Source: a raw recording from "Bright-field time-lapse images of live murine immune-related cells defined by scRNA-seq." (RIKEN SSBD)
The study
The depositors filmed single live mouse cells in bright field, then isolated each with an automated cell picker and profiled it by single-cell RNA sequencing, which gave its type. One set covers three cell lines (T cell, leukemia, hematopoietic progenitor); another covers primary blood CD4+ T, CD8+ T and B cells.

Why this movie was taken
It is one of many recordings in a collection pairing label-free images of single cells with a sequencing-defined type; it was not chosen for any event and may be uneventful. This cell was assigned to the T cell line; the lines were apparently imaged as a mixture (inferred from the file name). Greyscale transmitted light, Nikon Ti2-E, 20x objective, one focal plane; there is no reporter, and brightness is optical contrast that depends on focus. 30 frames, 1 min apart, 0 to 29 min. The field is a 32 x 32 µm crop, enlarged 4x from 100 x 100 pixels (0.08 µm per pixel as shown), so fine detail is interpolated; contrast is fixed. The crop appears re-centred on the cell in each frame, so travel cannot be read. No treatment is recorded; medium, temperature and substrate are unknown.

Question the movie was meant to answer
What do the outline, size and internal bright-field texture of this cell look like, and do they change over 29 min?

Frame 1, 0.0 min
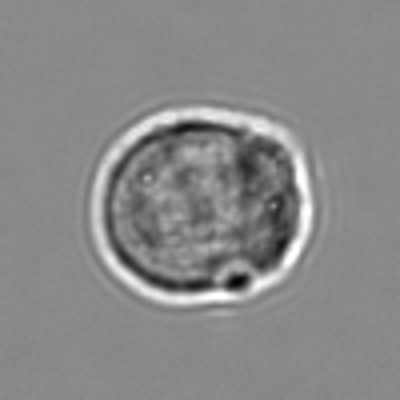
This is a single mouse cell from a T cell line, a proliferating lymphoblast that normally grows in suspension. In such cells a large nucleus fills most of the volume, and mitochondria, Golgi, vesicles and the centrosome crowd into the remaining cytoplasm, often on one side. A contractile actomyosin cortex under the membrane keeps an unpolarised cell round; local weakening of it lets blebs form, while directed actin assembly drives protrusion and crawling. The recording asks how stable this cell's outline, size and texture are over 29 min without a label, before sequencing gives its identity.

The cell is now intact and nearly round, about 15 by 13 µm inside its bright rim, a size that fits a cycling line better than a small resting lymphocyte. It has no lamellipodium or trailing uropod, so it does not look migratory. Its contents are asymmetric: a broad, paler, mottled region is probably the nucleus, and a darker, coarser cap at one side probably holds the organelle-rich cytoplasm. Two tiny refractile points could be lipid droplets or vesicles. Where the cap meets the lower margin, a compact dark body with a pale surround interrupts the cortex; it could be a small bleb, a membrane fold or an attached particle, and its behaviour over time should help separate these.

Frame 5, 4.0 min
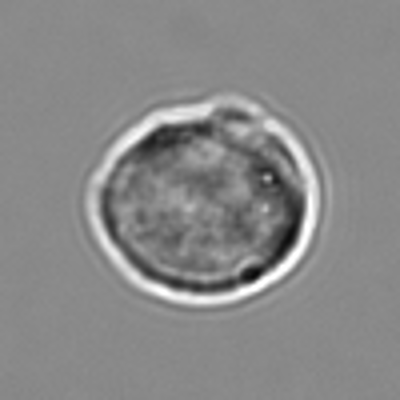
The cell is remodelling its surface locally while its overall size stays about the same. The margin beside the organelle-rich cap is restless, with a small irregularity at 1 min and, by 2 min, a blurred swelling of the upper contour that rises about 0.7 µm and has partly subsided at 3 min. By 4 min a low bulge about 4 to 5 µm wide has appeared there, so it formed within roughly a minute, and a thinner pale crescent about 4 µm long continues from it along the cap. A paler zone separates the outer edge from a darker line inside along this whole stretch, which fits a broad bleb: cytosol pushes the membrane away from a weakened cortex and leaves organelles behind. An actin-driven ruffle could look similar, and whether the bulge rounds and retracts or folds and travels should help decide.

The dark body at the lower margin fades into the cortex at 1 min but is otherwise still there, making a transient bleb less likely than a fold, granule or attached particle. Refractile points persist in the cap but change position and brightness, probably through vesicle movement, cell rotation or focus; the one on the opposite side is lost by 4 min.

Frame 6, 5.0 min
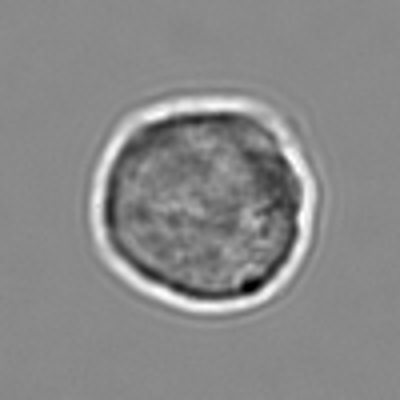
The bulge has merged into the rounded outline within a minute, but mostly by the cell filling out around it and not by its edge drawing in. The outer margin at the bulge stays where it was or slightly farther out, while the upper margin next to it moves out by about 0.6 µm and the lower margin by nearly 1 µm, so the cell is rounder, about 15.5 by 15 µm instead of 16 by 14 µm. In other cells, blebs expand in 10 to 30 s and are then retracted over 1 to 2 min as a new cortex contracts beneath them (PMC4632591). Here the bulge has more likely been consolidated, as cytosol and organelles moved into it. A pale pocket just inside the smoothed margin, backed by a darker line, may be the last of its organelle-poor cytosol. A partial roll could also hide the bulge.

The restlessness has not ended. Further along the cap side, the cortex flattens and then forms a low swelling, about 4 to 5 µm long, ending at a shallow notch. This could be a second bleb or the first disturbance moving around the cell, so a travelling ruffle remains possible.

The cap's two refractile points are no longer visible, probably through vesicle movement, rotation or focus. The dark body keeps its place at the lower margin, suggesting the cell has not rolled far in the image plane.

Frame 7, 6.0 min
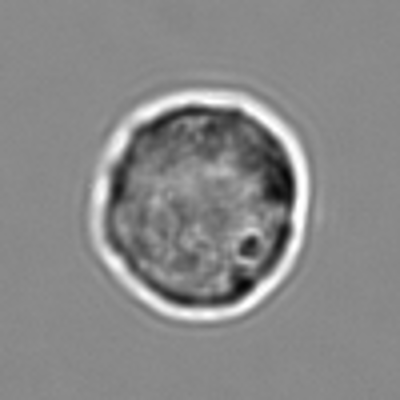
The cell has evened out the second swelling within a minute, leaving a smooth, dark-edged curve and only a shallow notch. The margin there moves by no more than about 0.3 µm, so this looks more like cortex firming up beneath a low swelling than a bleb being pulled far in. The larger movement is elsewhere: the lower-left margin moves out by up to about 0.8 µm and the upper margin by about half as much, so the cell is now slightly taller than wide. A dense patch about 2 by 3.5 µm lies under the smoothed margin, perhaps organelles or folded membrane gathered behind the cortex. The opposite upper margin has also become slightly faceted and notched, so surface activity is no longer confined to the cap side, which weakens the idea of a single travelling ruffle.

The clearest change is inside the outline: a dark body nearly 2 µm wide with a pale ring now sits about 3 µm inward from the older dark body, which stays at the margin and has a short inward extension. Its contrast resembles the cell's own edge, hinting at dense material rather than a watery vacuole, though focus could reverse this. It may be a dense vesicle, or a small bleb or fold seen end-on above or below the cell. Sudden appearance could mean formation or movement into focus.

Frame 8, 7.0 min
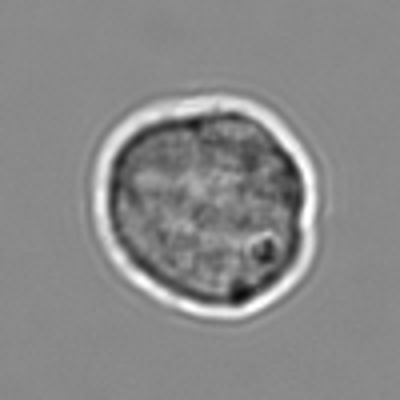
The cell is still reshaping its cortex in patches without changing much in size, at about 15 µm inside its rim both ways. The notch on the cap side has deepened slightly instead of relaxing, so it has outlasted the swelling it bordered. It may mark a stretch of cortex still contracting or anchored, with softer membrane bulging beside it. The faceted upper-left margin has rounded out, while a shallow dip with a dark spot has appeared at the top beside a low shoulder.

The dense patch under the cap-side margin has mostly dispersed, which fits briefly crowded organelles or folded membrane better than a fixed structure, though a focus change could contribute.

The ringed dark body has persisted, making a momentary focus artefact less likely. Its ring is now open on one side and its core uneven, and it lies nearer 4 µm from the marginal dark body. An irregular vesicle or a surface fold seen face-on both remain possible. The marginal body now sits at a blunt corner of the outline, consistent with a cortical fold or attachment.

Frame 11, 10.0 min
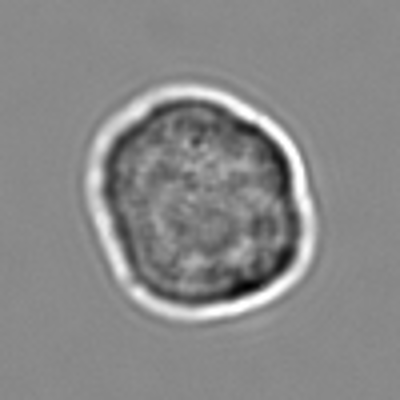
The cell has run a bleb-like cycle at the upper margin. The low shoulder of 7 min has grown by 8 min into a rounded bulge several micrometres wide, rising nearly 1 µm, where the dark boundary line is broken and the contents are pale, as expected of organelle-poor cytosol. By 9 min a dark line follows the bulge's outer edge around a pale pocket and the edge has come back by about 0.5 to 0.7 µm; by 10 min part of that stretch is drawn into a shallow dip. Cortex rebuilding and contracting under the detached membrane would explain this order, although the line is optical contrast, not labelled actin.

The ringed dark body shifts to the cap-side margin by 8 min, shrinks or loses contrast by 9 min and is no longer distinct at 10 min. A dark strip about 5 µm long now runs beside the older marginal body, so the two may have joined in a surface fold, though a vesicle leaving focus remains possible.

The lower-left flank has flattened and the cell is slightly elongated, about 17 by 15 µm, without a lasting front or uropod. Its projected area is now the largest so far, nearly a fifth above that of the first minutes, which flattening, a roll or focus could explain better than growth.

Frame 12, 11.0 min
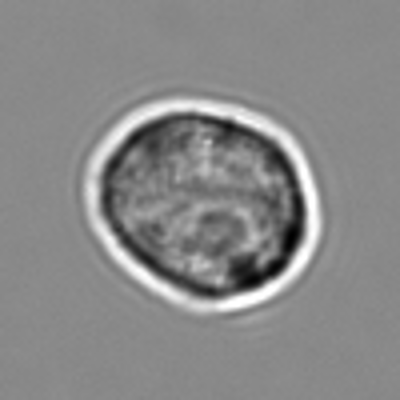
The cell has pulled in much of its outline within a minute. The upper margin and the lower-left flank each draw in by about 1 µm, while the end opposite the cap moves out by about 0.6 µm, and projected area falls by roughly 8%. The dips on the upper and cap-side margins have nearly gone, and a continuous dark boundary line follows the edge. The cell is now about 16 by 15 µm, with its long axis lying more crosswise; the lower-left flank stays flattened. Contraction of cortex on two flanks would push cytosol toward the ends, but the loss of area, and interior texture that appears turned by about 10 to 15°, suggest that the cell has also turned, rolled or changed focus.

The interior has changed too: a rounded, darker domain about 4 µm wide with a pale border now stands out near the cap, where only a faint version lay at 10 min, and a dark band crosses above it. These could be a nucleolus or nuclear lobe and a crease in the nucleus, or surface folds seen face-on; a roll or focus change may have revealed them.

The dark marginal strip now has a blunt inward projection about 2 µm across, and a second dense patch lies farther up the cap margin, so the dense material has rearranged rather than been lost, favouring a persistent fold or inclusion over a transient bleb.

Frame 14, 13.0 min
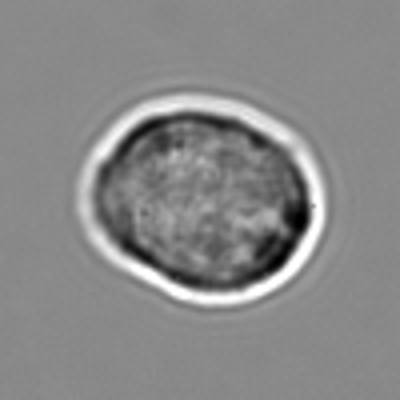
The cell has started another bleb-like swelling, now at the end opposite the organelle-rich cap. At 12 min the dark boundary there is weak, with a pale crescent inside it. By 13 min the swelling spans about 6 to 7 µm and has risen about 0.5 µm, still backed by a darker inner line, as if cytosol is lifting membrane off a weakened cortex. The flank below has gone from flat to slightly concave, perhaps a stretch of cortex contracting beside the softer one. Together these lengthen the cell to about 17 by 14 µm. A smaller protrusion on the lower margin, with a broken boundary at 12 min, is gone by 13 min, so separate patches are cycling at once.

The rounded domain is still recognisable at 12 min and loses contrast by 13 min, along with the dark band. In a single focal plane such fading cannot tell a nucleolus or nuclear lobe that has moved out of focus from a surface fold that has smoothed away. The dense marginal material persists as a compact body plus a short strip parallel to the edge. Both lie farther up the cap side than at 11 min, and the interior texture appears turned the same way, so the cell is probably turning slowly in the image plane. Its changing form still fits a pliable fold or inclusion better than a rigid particle.

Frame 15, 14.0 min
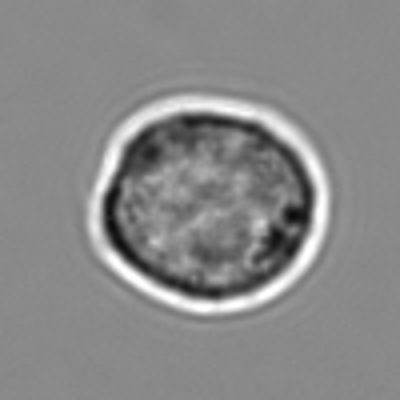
The cell has pulled in the swelling opposite the cap within about a minute of its peak, completing another bleb-like cycle. Its end is now bounded by a thick, continuous dark line where the boundary was weak, and the inner dark line is gone, as expected if contractile cortex has rebuilt under the membrane. The concave flank below has filled out to gently convex, so that contraction was temporary too. The cell is again rounder, about 16.5 by 15 µm.

Just above the retracted end, the margin now has a shallow dip, and the adjoining upper flank shows a weaker boundary over a grey zone with a dark spot about 1 µm across. This may be the next softened patch of cortex, or a fold left by the retraction.

The dense material at the opposite margin has changed again: its strip is now an irregular hook reaching inward, with pale gaps separating parts of it from the edge. Such rapid reshaping further supports a pliable fold or clustered inclusions over one rigid particle.

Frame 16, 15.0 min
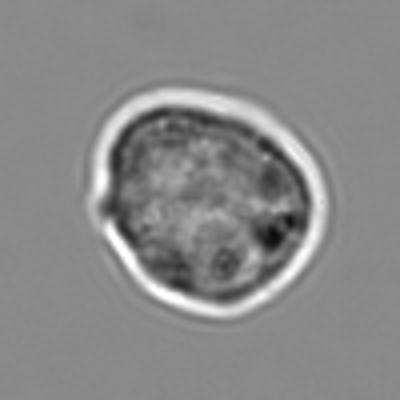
The cell has carried its surface activity onto the upper flank that looked weak a minute ago. That flank has swelled outward by roughly 1 µm into a broad, rounded shoulder and already has a continuous dark boundary, which supports it having been the next softened patch of cortex. The neighbouring flank below has drawn in and flattened again. Between them, the end opposite the cap has shrunk to a nub 1 to 2 µm across that interrupts the bright rim, probably membrane gathered between yielding and contracting cortex, though a tiny new bleb or attached debris could look similar.

A ringed dark body nearly 2 µm wide has appeared near the lower margin, within a rounded, pale-edged domain. It resembles the one seen from 6 min, but continuity cannot be shown; a vesicle, a fold seen face-on or a change in focus could each explain it. The dense marginal material has compacted from a hook into a clump with grey cytoplasm between much of it and the edge, which makes internal inclusions somewhat likelier than a purely cortical fold.

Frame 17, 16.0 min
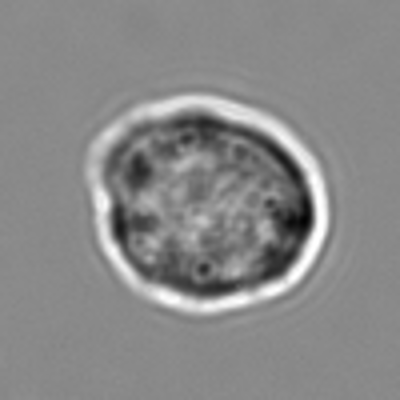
The cell has started another bleb-like swelling on the shoulder that seemed to have rebuilt its boundary a minute ago, so that cortex either weakened again or was never fully reinforced. The swelling has a blurred, grey boundary, and a dark patch about 2 by 3 µm sits behind it, as if organelles lag while cytosol pushes outward. The upper flank beside it has drawn in to a shallow dip, and the nub below has been absorbed into a smooth, dark-edged margin with only a notch left. That rapid loss favours gathered membrane or a tiny bleb over debris.

Several ringed dark dots, each about 1 µm or less, now lie around the periphery, including one near the site of the larger ringed body. They are probably vesicles or lipid droplets, but appearing together with finer texture throughout suggests a roll or focus change rather than sudden formation. The dense clump now merges with the cap-side edge, so its internal position at 15 min is less certain.

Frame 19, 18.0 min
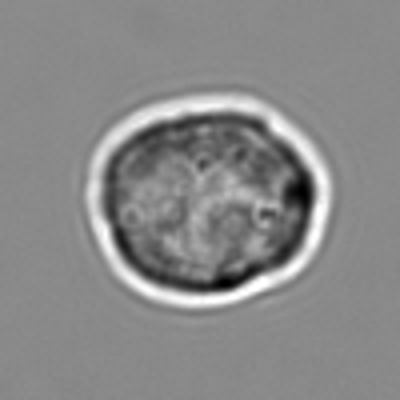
The cell has drawn in its upper shoulder, but more slowly than in earlier cycles. By 17 min the shoulder has regained a dark boundary with almost no inward movement, and only by 18 min has it come in, by about 0.5 to 0.9 µm. That order fits cortex reassembling first and contracting afterwards. At the organelle-rich cap, a stretch about 5 µm long beside a notch loses its dark boundary at 17 min and has a thick one again at 18 min. Its outline moves by only about 0.2 µm, so this could be membrane lifting slightly from a weakened cortex, or a brief tilt or focus change. The cell remains about 16.5 by 14 µm.

The dense clump offers a clue: grey cytoplasm separates it from the membrane at 17 min, and it meets the edge again at 18 min. This fits internal material left behind as the membrane lifts, and may explain the similar gap at 15 min, though part of the dark edge could be gathered cortex. If it is the same material throughout, it has shifted about 70° around the margin since 10 min. The interior texture has turned the same way, but the rounded domain by only about 25°, so a slow turn of the cell is probably combined with movement inside it. A nearby ringed body lies farther inward by 18 min, with an irregular core. Two dots beneath the upper margin persist, supporting real vesicles or droplets, while the lower cap-side flank has become slightly concave.

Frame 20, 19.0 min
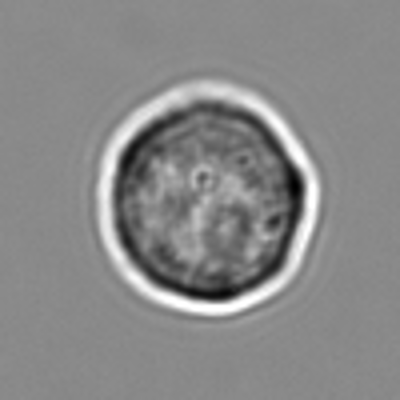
The cell has rounded up within a minute, from about 16.5 by 14 µm to 15 by 15.5 µm, probably by redistributing cytosol as tension evens out around its cortex. The concave lower cap-side flank has filled out and the notch above it has become a straight stretch, so neither was a lasting constriction. The upper margin has moved outward into a low dome with a greyer boundary and a faint inner arc. The two dots beneath it did not follow, and their distance from that edge has grown from about 4 to nearly 6 µm for the more central one. This could be cytosol entering another softened patch, although a slight roll might look similar.

These dots and the ringed body near the cap keep roughly the same arrangement, favouring real vesicles or droplets in a cell that has not turned far. The ringed body's core is now a single oval, so its irregular shape may partly reflect focus. The dense clump has flattened against the membrane at a blunt corner, again behaving as deformable material.

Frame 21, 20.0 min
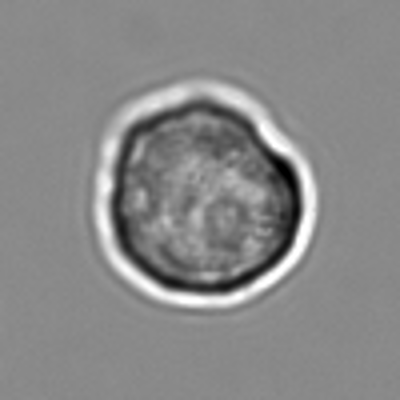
The cell is contracting a new stretch of cortex between its upper dome and the organelle-rich cap, where a nearly straight flank moves in by about 1 µm within a minute and becomes a smooth dent, roughly 0.5 µm deep relative to its shoulders. The continuous dark edge there fits local actomyosin tension pulling the membrane in, although softer cortex bulging on either side would look similar. The upper dome has tightened into a blunt peak behind a continuous dark boundary, as if its cortex has reinforced, and the opposite upper flank has become angular. Overall size stays about 15.5 by 15.5 µm, so the change is mainly redistribution.

The dense clump has spread into a dark crescent 4 to 5 µm long beside the dent, perhaps joined by gathered cortex. The ringed vesicles or droplets lose their distinct rings together, more likely through a slight roll or focus shift than simultaneous loss. A darker, pale-centred domain about 4 µm wide keeps its place near the middle and may be a nucleolus or nuclear lobe, although the earlier one faded.

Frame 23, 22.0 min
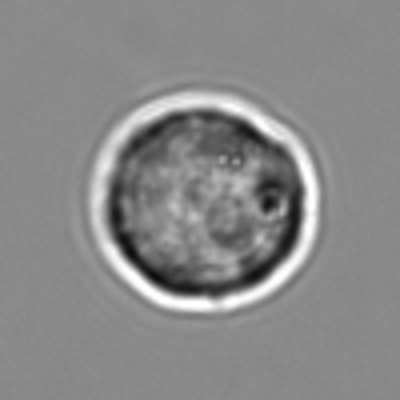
The cell has narrowed the dent beside its cap and then largely released it, so this was another temporary contraction and not a lasting constriction. At 21 min the dent is a sharp notch, no deeper than a minute before (about 0.5 µm), and the cap beside it a blunt corner. By 22 min the floor of the notch has moved outward, the upper flank next to it has drawn in, the flank is only slightly flattened, and the cap has rounded outward. Inward pull by actomyosin followed by relaxation, with tension passing to the neighbouring cortex, would explain this, with little change in overall size (about 15.5 by 15 µm).

As the cap margin rounds, the dense clump stays behind as a dark body nearly 2 µm wide, with grey cytoplasm between it and the edge. This strengthens the case for an internal inclusion, although a fold seen face-on remains possible.

Two refractile points, probably vesicles or droplets, go from about 2.4 to 1.1 µm apart in a minute, if they are the same pair. Slow transport, cytoplasmic flow or a roll could bring them together. The pale-centred domain keeps its place, making a nucleolus or nuclear lobe more plausible and a large roll less so.

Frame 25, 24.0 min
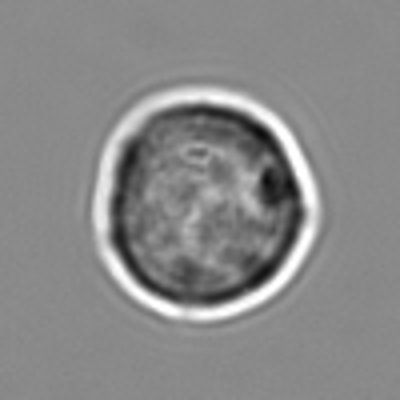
The cell has moved its surface activity around the upper margin again. By 23 min the flattened flank beside the cap has filled out into a shoulder, while the flank across the top from it has straightened. By 24 min the pattern has reversed: the shoulder is drawn nearly straight behind a dark edge, and the opposite flank bulges with a weak, grey boundary. This suggests cytosol moving from newly contracted to softened cortex. Size barely changes, at about 15.5 by 16 µm.

The dense body is compact and clear of the edge at 23 min, then broadens and meets it again as that flank draws in. This favours internal material, perhaps pressed against or overlapping the cortex. It and the vesicle-like structures both shift around the cell in the same direction, but by different amounts, so a slight turn plus internal flow is likely. The paired points give way to one oval ringed body, through clustering or focus. The pale-centred domain has faded, so my nucleolus or nuclear-lobe reading is less secure than at 22 min.

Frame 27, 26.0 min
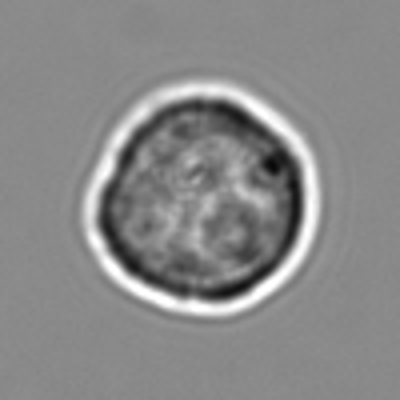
The cell has restored a continuous dark boundary along the upper flank opposite the cap by 25 min, consistent with cortex reassembling under a bleb, although that flank has drawn in by only about 0.2 µm and slightly further by 26 min. Meanwhile the lower margin pulls in by about 0.8 µm at 25 min, leaving a step that shrinks to a narrow break, and the side opposite the cap moves out by about 0.6 µm over the two minutes, mostly by 25 min, to lie below a new notch. Cortex contracting along the lower margin could be driving cytosol into that softer side. The flank above the cap, notched beside the dense body at 25 min, fills out to a straight edge by 26 min, so it is less likely to be the source. Size is about 16.5 by 16.5 µm, at the upper end of the earlier fluctuation.

The dense body looks two-lobed, then compacts to about 1.5 µm near the cap edge, again suggesting deformable or clustered material. The vesicle-like ring sharpens and then blurs, apparently farther inward, through transport, flow or focus. A pale-bordered domain about 5 µm wide has become clearer over both minutes, so its fading by 24 min was probably optical; that size favours a nuclear lobe or fold over a nucleolus.

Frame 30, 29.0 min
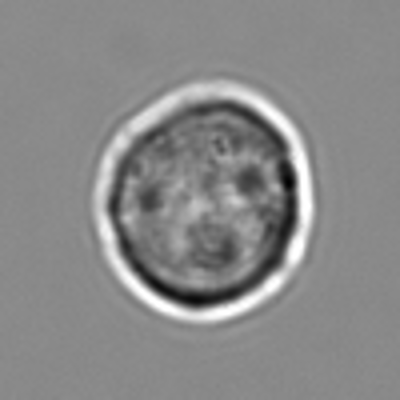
The cell keeps running local contraction and recovery, still without forming a lasting front or uropod. The side opposite the cap draws in by about 0.5 µm at 27 min, bulges out again by the same amount at 28 min, and draws in by about 0.7 µm at 29 min, so the long axis swings from upright to crosswise and back within three minutes. A dip with a weak edge forms above the cap at 28 min. By 29 min that dip has filled out behind a continuous dark line, while the upper flank opposite has flattened and a small notch marks the lower cap side. Shifting actomyosin tension explains this better than growth: at about 15.5 by 17 µm, size stays within its earlier range, with no sign of division or lysis.

The dense material merges with the edge, then resolves into a flattened body at the membrane and a fainter one inside, moving from about 2 to 3 µm apart. This suggests at least two inclusions, although a membrane fold could contribute. The vesicle-like ring, now nearer the upper margin, again shows paired cores, so its single-core appearance was probably optical. The nuclear-lobe candidate persists with a softer border. In the last minute it and the marginal dense body both shift around the cell in the same direction, as if the cell has turned slightly.

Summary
This T-line cell behaves like a rounded, unpolarised lymphoblast whose contractile cortex repeatedly weakens, bulges and recovers in patches. It starts nearly round with a small dark body at its margin (0 min). A cap-side bulge forms by 4 min and merges into the outline at 5 min as the cell fills out around it, with no clear retraction. Clearer out-and-back cycles follow at the upper margin (7 to 9 min), opposite the cap (11 to 15 min) and on the upper flank (15 to 18 min). At the cap, the edge weakens at 17 min with hardly any movement. A dent beside the cap forms at 20 min, narrows at 21 min and largely releases by 22 min, and alternating bulges and flattenings continue to 29 min. Most of these movements are about 0.5 to 1 µm.

Bulges often start with weak edges and end behind continuous dark ones, as in blebs of other cells, where pressure lifts the membrane and a rebuilt cortex draws it back over 1 to 2 min (PMC4632591). That mechanism is inferred, since neither actin nor pressure was measured, and edge darkness also depends on focus. No lasting lamellipodium or uropod, division or lysis appears.

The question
The movie answers it partly. The outline is clear: a rounded cell, roughly 13 to 17 µm across, that changes shape minute by minute (0, 7, 11, 15, 19, 20 and 29 min). Size is less certain. Its projected area is smallest over 0 to 3 min, rises by about a tenth by 5 to 6 min, and then fluctuates between 8 and 18% above the start. Rolling, flattening or focus could explain this; growth would be implausibly fast.

The texture is mottled, with dense bodies and small refractile points. The distinct dark cap at 0 min is much less obvious by 29 min. One focal plane cannot separate rearrangement from rolling or focus change. Another T-line recording shows a cell of similar size and restlessness, and a third raises a much larger pale bulge, so blebbing may be common in this line. Cells of the other lines also reshape, so the behaviour does not identify a T cell.

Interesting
1. Surface activity moves between sites, and one side sometimes draws in as another bulges (14, 19 and 24 min). At 19 min both ends draw in while the upper margin rises by over 1 µm at nearly constant area. Cytosol may shift from contracting to softened cortex, although a roll could mimic this. I am fairly confident of the cycling, less so of the coupling. Faster imaging with F-actin, myosin and membrane reporters, with and without myosin II inhibition, would test both.

2. A dense, deformable body separates from the edge at the cap (15, 17 and 22 min) and rejoins it later. It holds its place for 10 min and then shifts roughly 70° around the margin by 18 min, with the interior texture turning the same way but the rounded domain turning less. A slow turn of the cell plus internal movement is likely. The body could be clustered vesicles, a lysosome or a membrane fold. I moderately favour internal material, but its continuity from 0 min is unproven. Membrane and lysosome dyes with z-stacks would distinguish these.

3. A pale-bordered domain 4 to 5 µm wide fades and returns in much the same region from about 10 to 29 min, which favours a real internal structure, perhaps a nuclear lobe, over passing surface folds. Two diffuse dark spots, each about 2 µm wide, flank the interior at 29 min. They could be nucleoli, so the inner one need not be the second inclusion I proposed. My confidence is low; DNA and nucleolar labels in three dimensions would decide.

